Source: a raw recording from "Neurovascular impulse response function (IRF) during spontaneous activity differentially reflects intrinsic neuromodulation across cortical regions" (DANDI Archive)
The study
The authors use widefield imaging of dorsal cortex in awake, head-fixed mice to ask whether the coupling between spontaneous neuronal activity and haemodynamics depends on neuromodulation.

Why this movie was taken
It is one of many resting-state recordings, not selected for its content; no stimulus is given. Female Thy1-jRGECO1a mouse with an implanted cannula (no drug is mentioned), window over one hemisphere, anterior up (picture may be rotated or mirrored). Left: population neuronal calcium (jRGECO1a). Middle: norepinephrine (GRAB-NE). Right: total haemoglobin from reflectance; dilating vessels brighten. All show the same field as change from each pixel's clip median, brighter being more; contrast differs between panels. Fluorescence was corrected for haemoglobin absorption, but vessel artefacts can remain; motion and bleaching were not corrected. Single cells are not resolved. 181 frames, 0.3 s apart, 0-54 s; in the middle and right panels every other frame is interpolated. Scale not recorded. Measured separately: pupil 38% of eye diameter at the start, widest (about 60%) at 12-16 s, near 40% by 22-24 s, smaller rises at 24-30 and 40-46 s; body movement highest at 8-14 and 20-22 s.

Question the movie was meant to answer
How do calcium, norepinephrine and blood volume vary over space and time at rest, and how do they relate to each other and to arousal?

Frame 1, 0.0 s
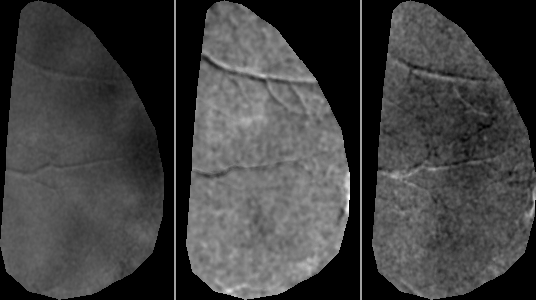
This is the dorsal cortex of an awake mouse, where three linked systems are followed together. Thy1-expressing excitatory neurons carry jRGECO1a, so its signal reports pooled calcium from spiking and neuropil activity. Locus coeruleus axons branch across the whole cortex and release norepinephrine, which GRAB-NE senses outside the cells. Pial and penetrating arterioles set local blood volume, read as total haemoglobin. In other work, active neurons dilate nearby arterioles within a second or two, while norepinephrine rises with arousal and can constrict vessels through adrenergic receptors on smooth muscle and act on astrocytes and neurons as well. With no stimulus, the recording asks how far blood volume follows local neurons and how far it follows arousal.

The animal starts in a fairly low arousal state, with the pupil at 38% of eye diameter. Calcium is uneven, lowest in lateral cortex midway along the hemisphere, so regional populations are not equally active. Norepinephrine is more uniform across the tissue, as expected of a diffuse projection. Blood volume is lower in central and lateral cortex than near the midline, roughly overlapping the low-calcium area, though one frame cannot show coupling. The paired dark and bright edges along large vessels probably reflect slight brain movement, not dilation.

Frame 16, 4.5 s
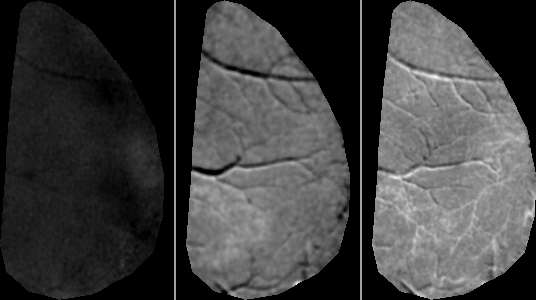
Cortical excitatory neurons fall into a quiet phase, and blood volume then rises. Calcium drops across the hemisphere at about 2.1 s and is lowest at 4.5 s, too fast to be bleaching alone. Meanwhile lateral populations fire in brief local bursts, with a posterior-lateral patch strongest at 0.9 s, still active at 1.5 s and active again at 3.6 s. The low lateral calcium noted at 0 s was therefore momentary.

Total haemoglobin fluctuates by less than 1 µM until 4.2 s, then increases over most of the cortex by 4.5 s. Fine branching vessels in posterior cortex brighten along their length, which suggests arterial dilation, although the paired edges on the large vessels still indicate movement. The lag fits a delayed vascular response to the earlier, higher calcium, but the rise is far wider than the lateral bursts, so a shared or systemic drive is also possible.

Norepinephrine signal jumps hemisphere-wide by about 1.4% at 1.8 s and is back down by 2.4 s. So brief an excursion, one genuine sample long, is weak evidence for release: in this study's mutant-sensor control, fluorescence jumps almost as far with no norepinephrine sensitivity. There is no sustained surge. The dark vessels in its panel probably reflect haemoglobin absorption and motion.

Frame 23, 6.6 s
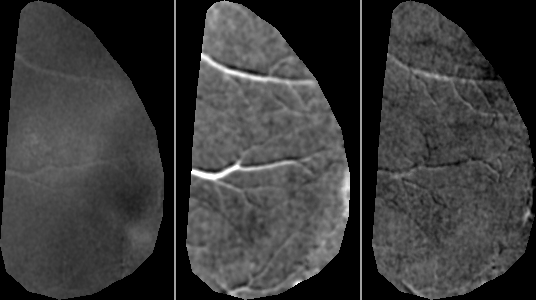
Cortical arterioles relax back from their brief dilation while excitatory neurons resume activity. Total haemoglobin peaks at 4.8 s, then falls across the hemisphere, fastest after 6.0 s, and the fine posterior branches that had brightened fade into the tissue, as expected if they narrow again. Calcium moves differently: populations in medial cortex midway along the hemisphere become active by 4.8-5.4 s, quieten at 6.0-6.3 s, then rise again at 6.6 s. Small lateral patches flicker on their own schedule.

Blood volume is therefore low while calcium is recovering. This fits a vascular response trailing the quiet phase near 4.5 s by about two seconds, although a systemic fluctuation could also lower it.

Norepinephrine dips across the whole hemisphere at 5.4 s, to about -1.3%, deepest in anterior-medial cortex, and only partly recovers by 6.0-6.6 s. There is no surge before or during the fall in blood volume, so noradrenergic constriction is not evident. The large vessels' reversal from dark to bright in the GRAB-NE signal probably reflects motion and residual haemoglobin absorption, not release.

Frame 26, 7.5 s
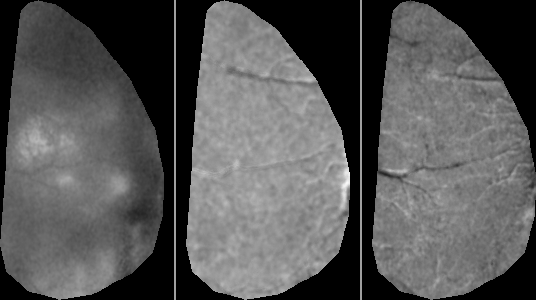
The cortex is shifting from quiet towards an aroused state, with excitatory populations and noradrenergic axons probably becoming active together. The posterior-lateral patch peaks near 6.9 s and fades, while separate populations switch on from 7.2 s: a medial cluster midway along the hemisphere, a small focus just behind it, a lateral one and the posterior edge. All are clearly raised by 7.5 s, while anterior cortex stays low. These may be limb, whisker and visual areas engaged as movement begins, since measured movement is highest from 8 s.

Norepinephrine rises almost uniformly across the tissue by about 1.5% between 6.6 and 7.2 s and holds to 7.5 s, unlike the single-sample jump at 1.8 s, probably from locus coeruleus firing. Its spread contrasts with the patchy calcium, and blood volume does not fall in step, so reduced haemoglobin absorption is an unlikely cause.

Total haemoglobin is lowest at 6.6 s and already recovering across the hemisphere by 7.2 s, before the strong calcium rise, with fine lateral and posterior branches brightening by 7.5 s. This may be early dilation, started by something wider than these local populations, with no constriction evident yet; the large vessels' changing edges still suggest motion.

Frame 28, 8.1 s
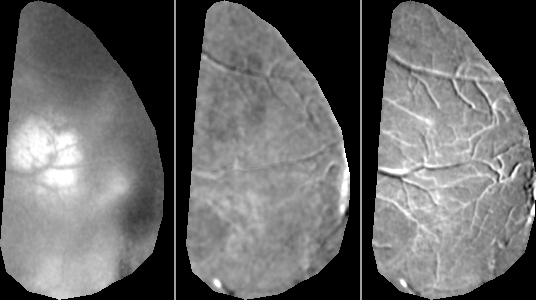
Sensorimotor populations recruit strongly as the animal starts to move, and blood volume rises with them. The medial cluster and the focus behind it surge by 7.8 s into an almost continuous active zone that is still intense at 8.1 s, and calcium rises over all the remaining cortex as well. This is probably limb cortex combining motor drive with sensory return. Posterior populations, possibly visual, surge by 7.8 s and stay high, the lateral focus keeps strengthening as its activity spreads, and anterior cortex rises least. Vessels crossing the active zone mask the fluorescence beneath them.

Total haemoglobin has climbed by about 2 µM since 6.6 s, and tissue between the vessels is now fuller over the active zone than in anterior or far-lateral cortex. Dilation is therefore likely, part hemisphere-wide and part local, although the sudden paired edges throughout the vascular tree also show brain displacement, so single branches cannot be trusted.

Norepinephrine does not build further: GRAB-NE falls and becomes patchy, especially anterior-medially. So quick a reversal weakens my reading of the 7.5 s rise as a sustained locus coeruleus surge; motion or imperfect haemoglobin correction may contribute.

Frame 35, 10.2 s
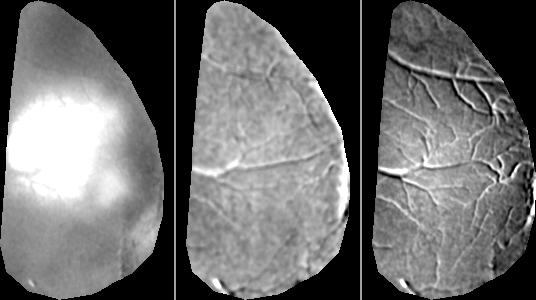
Sensorimotor populations ease, then fire again over a wider area, while the vessels serving them show the first local hyperaemia. Calcium in the medial cluster and the focus behind it wanes until 9.0 s without reaching baseline. The cluster rebounds at 9.3 s, the focus brightens at 9.6 s, and by 10.2 s activity has spread laterally and anteriorly into one broad zone, too bright for its peak to be read. Renewed limb movement, with its sensory return, probably drives this, since anterior cortex rises least.

Arterioles dilated after the first burst. At 8.4-9.0 s central branches are bright along their length with the tissue between them, about 2.5-2.9 µM over the focus against 0.3-0.7 µM anteriorly, roughly a second after calcium reached its 7.8-8.7 s plateau. Total haemoglobin then falls by 9.6 s, most in anterior and far-lateral cortex, and stays raised centrally, so that response has not ended when the second burst begins.

Norepinephrine recovers from its anterior-medial dip and is raised almost uniformly by 10.2 s. This fits arousal-linked release with constriction where neurons are less active, but the opposite swings of GRAB-NE and haemoglobin could also reflect incomplete absorption correction.

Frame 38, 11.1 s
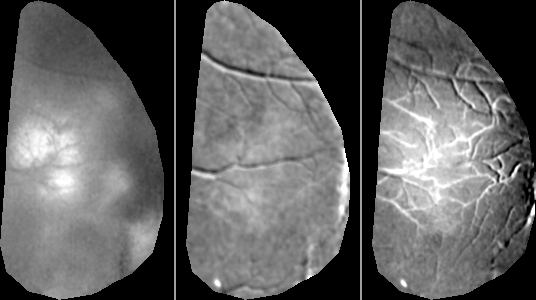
Sensorimotor neurons end their burst, and the vessels supplying them dilate further, a stronger local neurovascular response than the one at 8.4-9.0 s. Calcium falls hemisphere-wide fastest between 10.2 and 10.5 s as the broad zone collapses, then declines more slowly, leaving the medial cluster and the focus behind it active at 11.1 s with a weaker lateral focus. Firing probably dropped abruptly around 10.2 s, with indicator decay blurring its end.

Total haemoglobin, still raised centrally from the first burst, climbs again from 10.5 s around the active zone, and by 11.1 s its branching vessels are bright along their length with the tissue between them, unlike the paired edges of motion. The rise lags the calcium peak by about a second and extends somewhat posterior to the cluster, over the strongly active focus. Anterior and far-lateral cortex stay low, so a uniform systemic rise cannot explain the pattern.

Norepinephrine shows no further global surge and eases over most cortex. GRAB-NE stays about 1% higher in a posterior-central patch lying over the hyperaemia; a mutant sensor in the same study shows the same local rise with haemoglobin, so this patch is probably a correction error. Any noradrenergic constriction has not prevented this local dilation.

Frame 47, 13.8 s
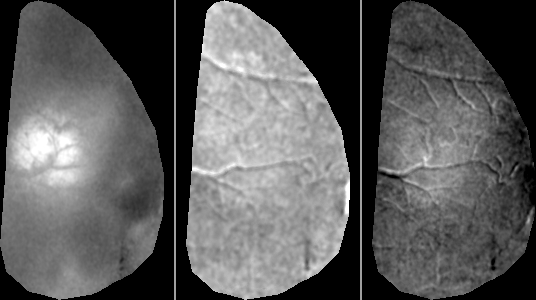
The local hyperaemia recedes as noradrenergic tone rises and sensorimotor neurons fire again. Blood volume peaks around 11.4-12.0 s, when central branches and the tissue between them are brightest, about 1.5 s after the calcium peak. It then falls across the hemisphere, and by 13.8 s anterior and lateral cortex are well below their usual level while the central zone still holds over 1 µM more than the rest.

Calcium fades, flickers up in the medial cluster at 12.0-12.3 s, reaches a lull at 12.6 s, restarts there by 12.9-13.2 s and is intense by 13.8 s, more confined than at 10.2 s. Vessels begin narrowing during that lull, probably as local drive fades, so their initial recovery needs no constrictor.

Norepinephrine fills its anterior-medial dip from 12.9 s and is high across the cortex by 13.8 s, as the measured pupil is near its widest, which favours real locus coeruleus release. Adrenergic constriction could deepen the later, widespread haemoglobin loss, though reduced absorption may inflate GRAB-NE. The new burst is too recent to judge its vascular response.

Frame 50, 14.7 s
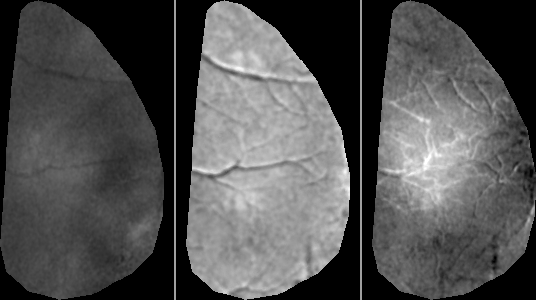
Sensorimotor neurons end their second strong burst since 10 s and the vessels supplying them dilate again, repeating the 11.1 s sequence. Calcium in the medial cluster falls in two steps, at 13.8-14.1 and 14.4-14.7 s. A weaker cluster, the focus behind it and the posterior-lateral patch remain active at 14.4 s, before the excitation that had been raised over the whole hemisphere since about 8 s subsides by 14.7 s, least in anterior cortex, where it was weakest. Posterior calcium falls although blood volume there is low, so haemoglobin absorption is an unlikely cause; a withdrawal of the excitatory drive that accompanied movement is more probable.

Total haemoglobin over the active zone rises by about 0.9 µM by 14.4 s and further by 14.7 s, filling central branches and the tissue between them within a second of intense firing. It again extends posterior to the cluster, over the focus and probably along shared arterioles.

Norepinephrine stays high until about 14.1-14.4 s, then eases slightly, so any adrenergic constriction does not block this local dilation, though it may help keep less active cortex low. The posterior-central GRAB-NE patch over the hyperaemia again suggests imperfect correction.

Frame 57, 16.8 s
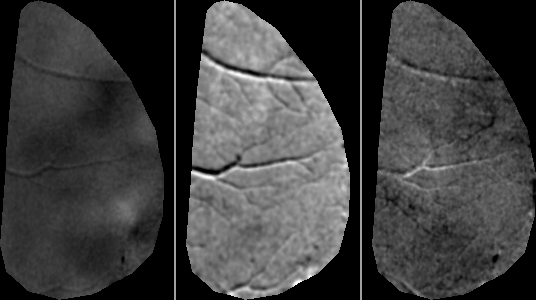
The second hyperaemia subsides as sensorimotor neurons stay quiet and activity moves to lateral cortex. Total haemoglobin peaks near 15.0 s, about 1.2 s after the calcium burst, has lost most of its central rise by 15.6 s and is gone by 16.8 s. By then fine posterior-medial branches and one lateral branch are dark, so some vessels have probably narrowed; the central trunk stays bright, but its paired edges in GRAB-NE mean motion may contribute.

The medial cluster does not restart, so loss of local drive can explain this decline. The posterior-lateral patch is active at 15.0-15.3 s, then a wider lateral band, possibly whisker or auditory cortex, fires at 16.2-16.5 s and shrinks by 16.8 s. Lateral blood volume shows no clear hyperaemia.

Norepinephrine reaches its highest level so far at 16.2 s, nearly uniform, then loses most of that elevation by 16.8 s as measured pupil dilation ends. Constriction under this high tone may assist the haemoglobin decline at 15.0-15.6 s. The posterior-central GRAB-NE patch fades with the hyperaemia, supporting imperfect correction; the anterior-medial patch outlasts it and may be real release.

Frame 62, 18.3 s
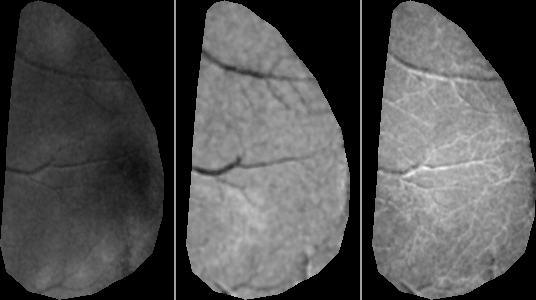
Cortical vessels now dilate across almost the whole hemisphere while excitatory neurons stay mostly quiet, unlike the local hyperaemias. Total haemoglobin barely changes until 17.4 s, then climbs quickly from 17.7 s. By 18.3 s fine branches and the tissue between them are bright, including the lateral branch that was dark at 16.8 s; posterior-medial cortex lags.

Central and lateral cortex rise together, by about 1.5-1.7 µM between 17.4 and 18.0 s, with central cortex reaching the higher level, so the rise does not start where the 16.2-16.5 s lateral band fired, and that firing cannot easily explain dilation in anterior and medial cortex. Calcium offers no matching global burst: its trough passes from anterior-lateral to lateral cortex, leaving weak posterior and anterior activity. A systemic pressure change or a shared vasomotor change as the pupil narrows is plausible.

Norepinephrine does not fall first: GRAB-NE strengthens anterior-medially at 17.1-17.4 s, rises broadly at 18.0 s together with blood volume and drops only by 18.3 s. This weakens simple release from noradrenergic constriction, though imperfect haemoglobin correction may distort these late changes.

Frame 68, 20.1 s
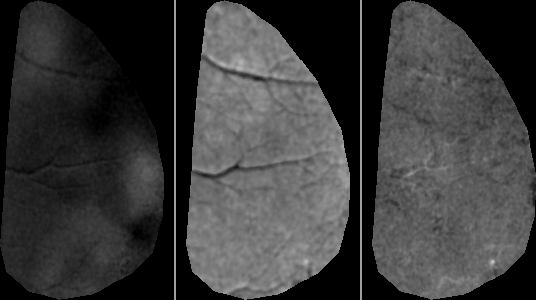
Cortical blood volume reverses from its broad dilation to a low state, while excitatory activity becomes confined mainly to lateral cortex. Total haemoglobin peaks at about 18.6 s, has fallen across most tissue by 19.2 s, and is low by 19.8-20.1 s with only weak central branches left. Vessels have probably narrowed together through a systemic or shared vasomotor influence, since medial calcium was already low and has no burst whose end could explain this fall.

Lateral populations fire in succession: anterior-lateral at 18.6-18.9 s, posterior-lateral at 19.5 s, then a lateral band strongest at 19.8 s. The posterior-lateral site is silent by 20.1 s, suggesting brief recruitment followed by suppression. Any vascular response to this band is still too early to expect.

Norepinephrine dips anterior-medially at 18.6 s, then is high and nearly uniform by 19.8 s. Renewed release as movement approaches could promote constriction, but with genuine samples only every 0.6 s and haemoglobin moving oppositely, neither a lead nor an absorption error can be ruled out.

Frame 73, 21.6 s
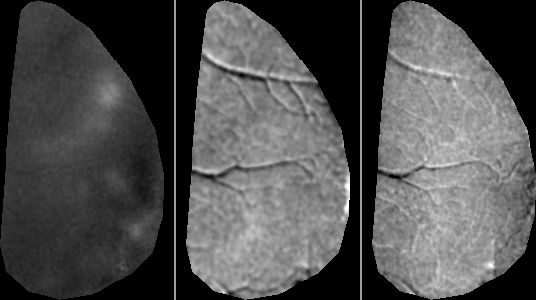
Cortical vessels refill across most of the hemisphere before excitatory neurons resume firing, so the new neuronal activity cannot have started the dilation. Total haemoglobin is lowest at 20.4 s, then climbs steadily from 20.7 s. By 21.6 s fine branches and the tissue between them are bright, although paired edges on the trunks show brain displacement as the animal moves.

Calcium falls instead. The lateral band shrinks to the tissue's edge by 20.4 s, and excitatory activity is low nearly everywhere at 21.0-21.3 s. At 21.6 s an anterior-lateral focus fires abruptly, with a weaker extension medially and small posterior-lateral patches. The 19.8 s lateral burst could contribute to nearby dilation, but far-lateral cortex stays comparatively low, so a movement-linked pressure change or shared vasomotor drive is more likely.

Norepinephrine dips by 20.4 s and partly recovers, strongest posterior-centrally by 21.3-21.6 s. Because it now rises with blood volume, constriction is not dominating, though that patch may again reflect imperfect haemoglobin correction.

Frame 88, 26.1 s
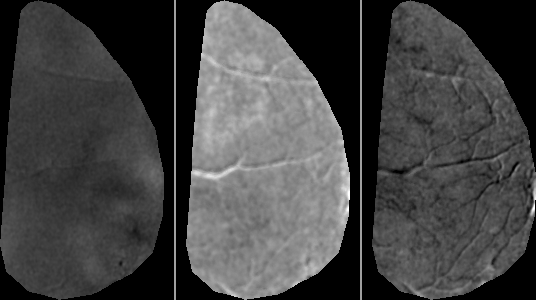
Sensorimotor neurons fire briefly and leave a small local hyperaemia, after which cortical vessels narrow together. At 21.9 s, at the end of the measured movement bout, the medial cluster and especially the focus behind it activate, their strongest firing since 14.4 s, and quieten by 22.5 s. Blood volume is highest hemisphere-wide at 21.6-22.2 s and mostly lost by 22.8 s, but cortex over the focus then stays about 0.7 µM fuller than the rest, a modest local response roughly a second after the burst.

Total haemoglobin recovers once more across the hemisphere at 24.0 s, too widely for the 23.1 s burst in anterior-lateral, medial and posterior-lateral cortex to explain alone. It then falls and is low by 26.1 s, when fine lateral and posterior branches are dark along their length, suggesting constriction. Calcium is mostly low from 24.0 s, with a posterior-lateral patch at 25.2 s, so fading drive may contribute.

Norepinephrine is lowest near 23.4 s while the pupil is small, partly recovers by 24.6 s as the pupil redilates, dips at 25.2 s and is high from 25.8 s, strongest anterior-medially. This fits renewed locus coeruleus release, though mutant-sensor fluorescence also swings about this far in one step. Haemoglobin falls first, so noradrenergic constriction more likely deepens the loss than starts it.

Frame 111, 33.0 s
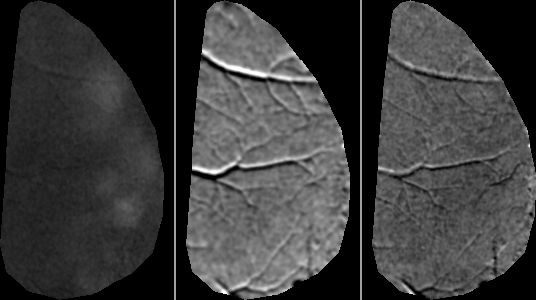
Cortical vessels swing between fuller and emptier states while excitatory activity shifts among lateral populations. Total haemoglobin recovers by 27.6 s, falls again by 28.2 s, is very low at 29.4 s, partly recovers by 30.6 s, falls at 31.2-31.8 s with the central branching vessels dark, and is partly refilled by 32.4-33.0 s. Calcium rises over central cortex by 28.5 s and is strongest in a posterior-lateral population at 29.4 s, just as blood volume bottoms. The later refilling shows no local hyperaemia at that site, so shared vasomotor or systemic drive probably dominates. By 33.0 s, anterior-lateral and posterior-lateral foci fire in otherwise quiet cortex.

Norepinephrine signal is raised on average while the pupil is wide, with peaks at 27.6, 28.8, 30.6 and 31.8 s, the last strongest anterior-medially, but it drops sharply between them, as at 28.2 and 31.2 s, and is falling at 33.0 s. Some peaks come with fuller vessels and some with emptier ones, and at 28.2 s both signals fall, so GRAB-NE does not mirror absorption. Mutant-sensor fluorescence jumps nearly as fast, so only the raised average is a candidate for release with constriction. The trunks' reversed edges at 33.0 s mean displacement, not dilation.

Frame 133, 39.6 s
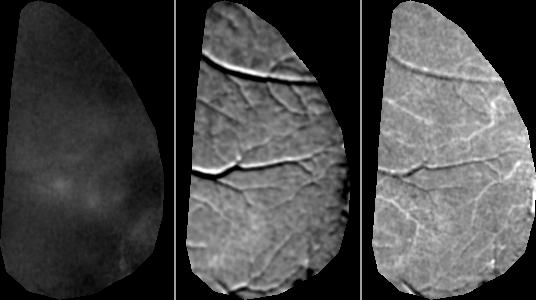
Cortical arterioles go from constricted to strongly dilated just after the excitatory network falls silent, and lateral cortex leads the change. Blood volume is very low at 34.2 s, with lateral and posterior-medial branches dark along their length, although lateral and posterior-lateral populations fire strongly at 33.6-33.9 s. It recovers to an intermediate level by 34.8-36.6 s and is low again at 37.8 s. Lateral populations fire at 37.2-37.8 s, and total haemoglobin beside them is over 1 µM above the rest by 38.4 s while posterior-medial cortex is still low, a probable local response. Calcium meanwhile sinks across the whole hemisphere at 38.1-38.4 s, its deepest trough so far. By 39.6 s the branches that were dark at 34.2 s are bright along their length and the whole hemisphere is fuller, far too wide for the lateral burst and too early for the medial cluster and the focus behind it, which are weakly active only from 39.3-39.6 s.

GRAB-NE is moderately raised at 34.2-34.8 s, drops at 35.4 s as the animal moves, returns near baseline, and is low hemisphere-wide at 39.0 s, just before the wide dilation. Waning constrictor tone could permit it, but that dip is one sample long, within the range of mutant-sensor noise.

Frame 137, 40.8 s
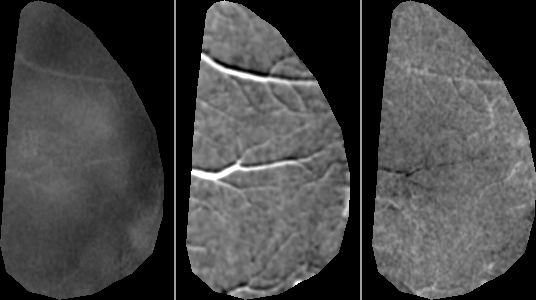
Cortical vessels leave their dilated state abruptly as noradrenergic signal recovers and excitatory neurons reawaken, possibly the start of another arousal episode. Total haemoglobin stays high until 40.2 s, then falls steeply by 40.8 s, most in central and medial cortex, while lateral branches remain faintly bright. The weak activity of the medial cluster seen at 39.6 s fades by 40.2 s and no local hyperaemia follows.

The posterior-lateral population fires briefly at 39.9 s, calcium is low nearly everywhere at 40.2-40.5 s, then a broad central zone activates by 40.8 s. This is too late to explain the dilation.

GRAB-NE falls across the whole hemisphere at 40.2 s, deepest anterior-medially, while vessels are fullest, then recovers to a nearly uniform, still slightly low level by 40.8 s as they empty. The measured rises in pupil and movement from 40 s make some real release plausible, and it could aid constriction. However, with 0.6 s sampling no lead is resolved, a mutant sensor swings as far in one step, and trunks bright in both fluorescence signals show displacement.

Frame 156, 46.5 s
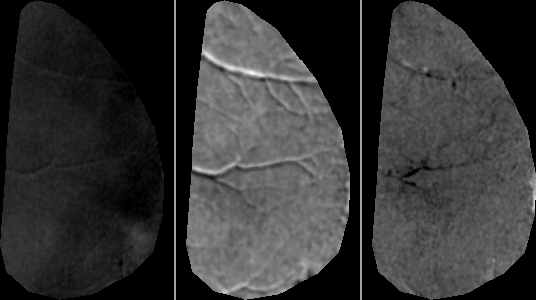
Cortical arterioles narrow twice with a partial refill between, and the two low-volume states differ in their noradrenergic signal. Blood volume stays intermediate to 42.6 s, is low at 43.2 s, recovers by 44.4-45.6 s, is low again at 46.2 s and is only partly refilled at 46.5 s. Central branches dark along their length suggest constriction, though motion shifts the trunks.

A posterior-lateral population fires strongly at 42.6-42.9 s. The tissue around it becomes about 0.4 µM fuller than the rest by 43.8 s, at most a weak local response within the wider fall. Calcium is then low across the hemisphere at 43.5-44.4 and 45.0-45.6 s, mostly after the first vascular low rather than with it. Anterior-lateral and posterior-lateral foci fire at 45.6 s, too local to explain these hemisphere-wide swings, so shared vasomotor or systemic drive probably dominates.

GRAB-NE is raised at 43.2-43.8 s, during the measured pupil rise, so noradrenergic constriction could contribute to the first narrowing. It is low at 45.6 s and still low at 46.2 s, when vessels are emptiest again, and recovers only as they refill. The second narrowing therefore has no rise in noradrenergic signal behind it, and GRAB-NE is not a mirror image of haemoglobin.

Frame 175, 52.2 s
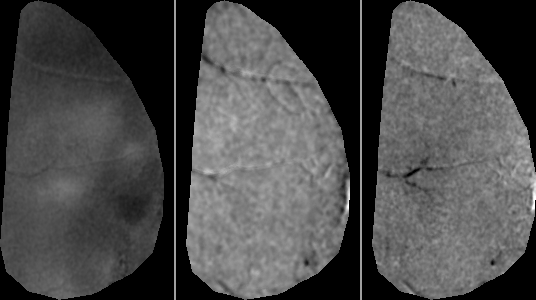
Excitatory activity leaves its quiet phase, first in brief lateral bursts and then across much of the cortex, while blood volume varies only mildly. A posterior-lateral population fires at 47.4 s, an anterior-lateral focus at 48.3 s and a lateral one at 50.4-50.7 s. Total haemoglobin recovers by 47.4 s to an intermediate level that peaks near 48.6 s, well below the dilated state of 39.6-40.2 s, dips at 49.2 s, recovers by 49.8 s and is slightly low at 51.6 s. No hyperaemia is confined to the active sites, so shared vasomotor or systemic drive probably dominates.

GRAB-NE falls by 47.4 s, partly recovers, and is very low at 50.4 s. The strong paired edges throughout the vascular tree then mean brain displacement, so that dip is not secure evidence of reduced release.

After a hemisphere-wide trough at 51.6 s, central cortex, the focus behind the medial cluster and a lateral focus are active together by 52.2 s, while a posterior-lateral patch stays silent. The animal moves more in this last interval, so a new movement-linked episode may be starting. GRAB-NE and total haemoglobin both rise from 51.6 s, so incomplete absorption correction cannot easily explain either fluorescence increase. Norepinephrine may be rising, but a single step cannot show it.

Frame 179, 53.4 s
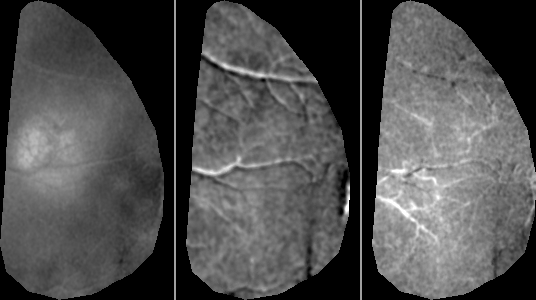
Sensorimotor neurons fire in sequence while arterioles nearby and posterior to them dilate, as the animal moves again. The focus behind the medial cluster strengthens by 52.5 s, and the medial cluster ignites by 52.8 s alongside a brief posterior rise. The cluster then persists, and by 53.4 s it is intense and spreading laterally, while posterior-lateral cortex stays quiet.

Total haemoglobin rises along the posterior-medial branches by 52.8 s. They are brighter still, with the tissue between them, at 53.4 s even as the trunks' paired edges weaken, so this is probably true dilation rather than displacement. Anterior and far-lateral cortex lag, favouring local neurovascular drive, perhaps from the focus active since 52.2 s. The cluster's strongest firing comes too late to have started it; its own response is still to come.

GRAB-NE falls by 52.8 s, so the rise I suggested at 52.2 s was not sustained. The fall is mainly anterior and lateral, while over the dilating posterior-medial tissue the signal holds near its earlier level. Waning noradrenergic tone is therefore a poor explanation for the local dilation, and the contrast may be no more than a haemoglobin correction error, since mutant-sensor fluorescence also rises where blood volume does.

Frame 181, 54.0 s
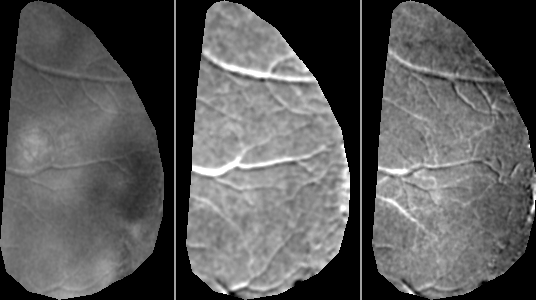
Excitatory activity spreads beyond the sensorimotor core while the posterior-medial hyperaemia largely persists. Calcium in the medial cluster eases from its 53.4 s peak and its lateral spread contracts, but the cluster and the focus behind it stay active, posterior populations surge and anterior cortex rises, so mean calcium over the hemisphere is the highest since the 13.8 s burst. Far-lateral cortex is the exception, staying near its resting level, and probably stands out as a trough because its surroundings rise.

Total haemoglobin drops mostly in anterior and far-lateral cortex. Over the focus and the posterior-medial branches it falls only from about 2.0 to 1.5 µM, still over 1 µM above the rest, so the local response continues. The medial cluster's own tissue is becoming fuller relative to the rest of the hemisphere, but only 0.6 s has passed since its intense firing, so the recording ends too early to judge its response.

GRAB-NE rises almost uniformly by about 1.6% in one step. Release with constriction where local drive is weak is plausible as the animal moves and the pupil begins to widen from 37 to 40% of eye diameter, but one 0.6 s step resolves no order. Trunks bright in all three signals show displacement, which may contribute to the rise.

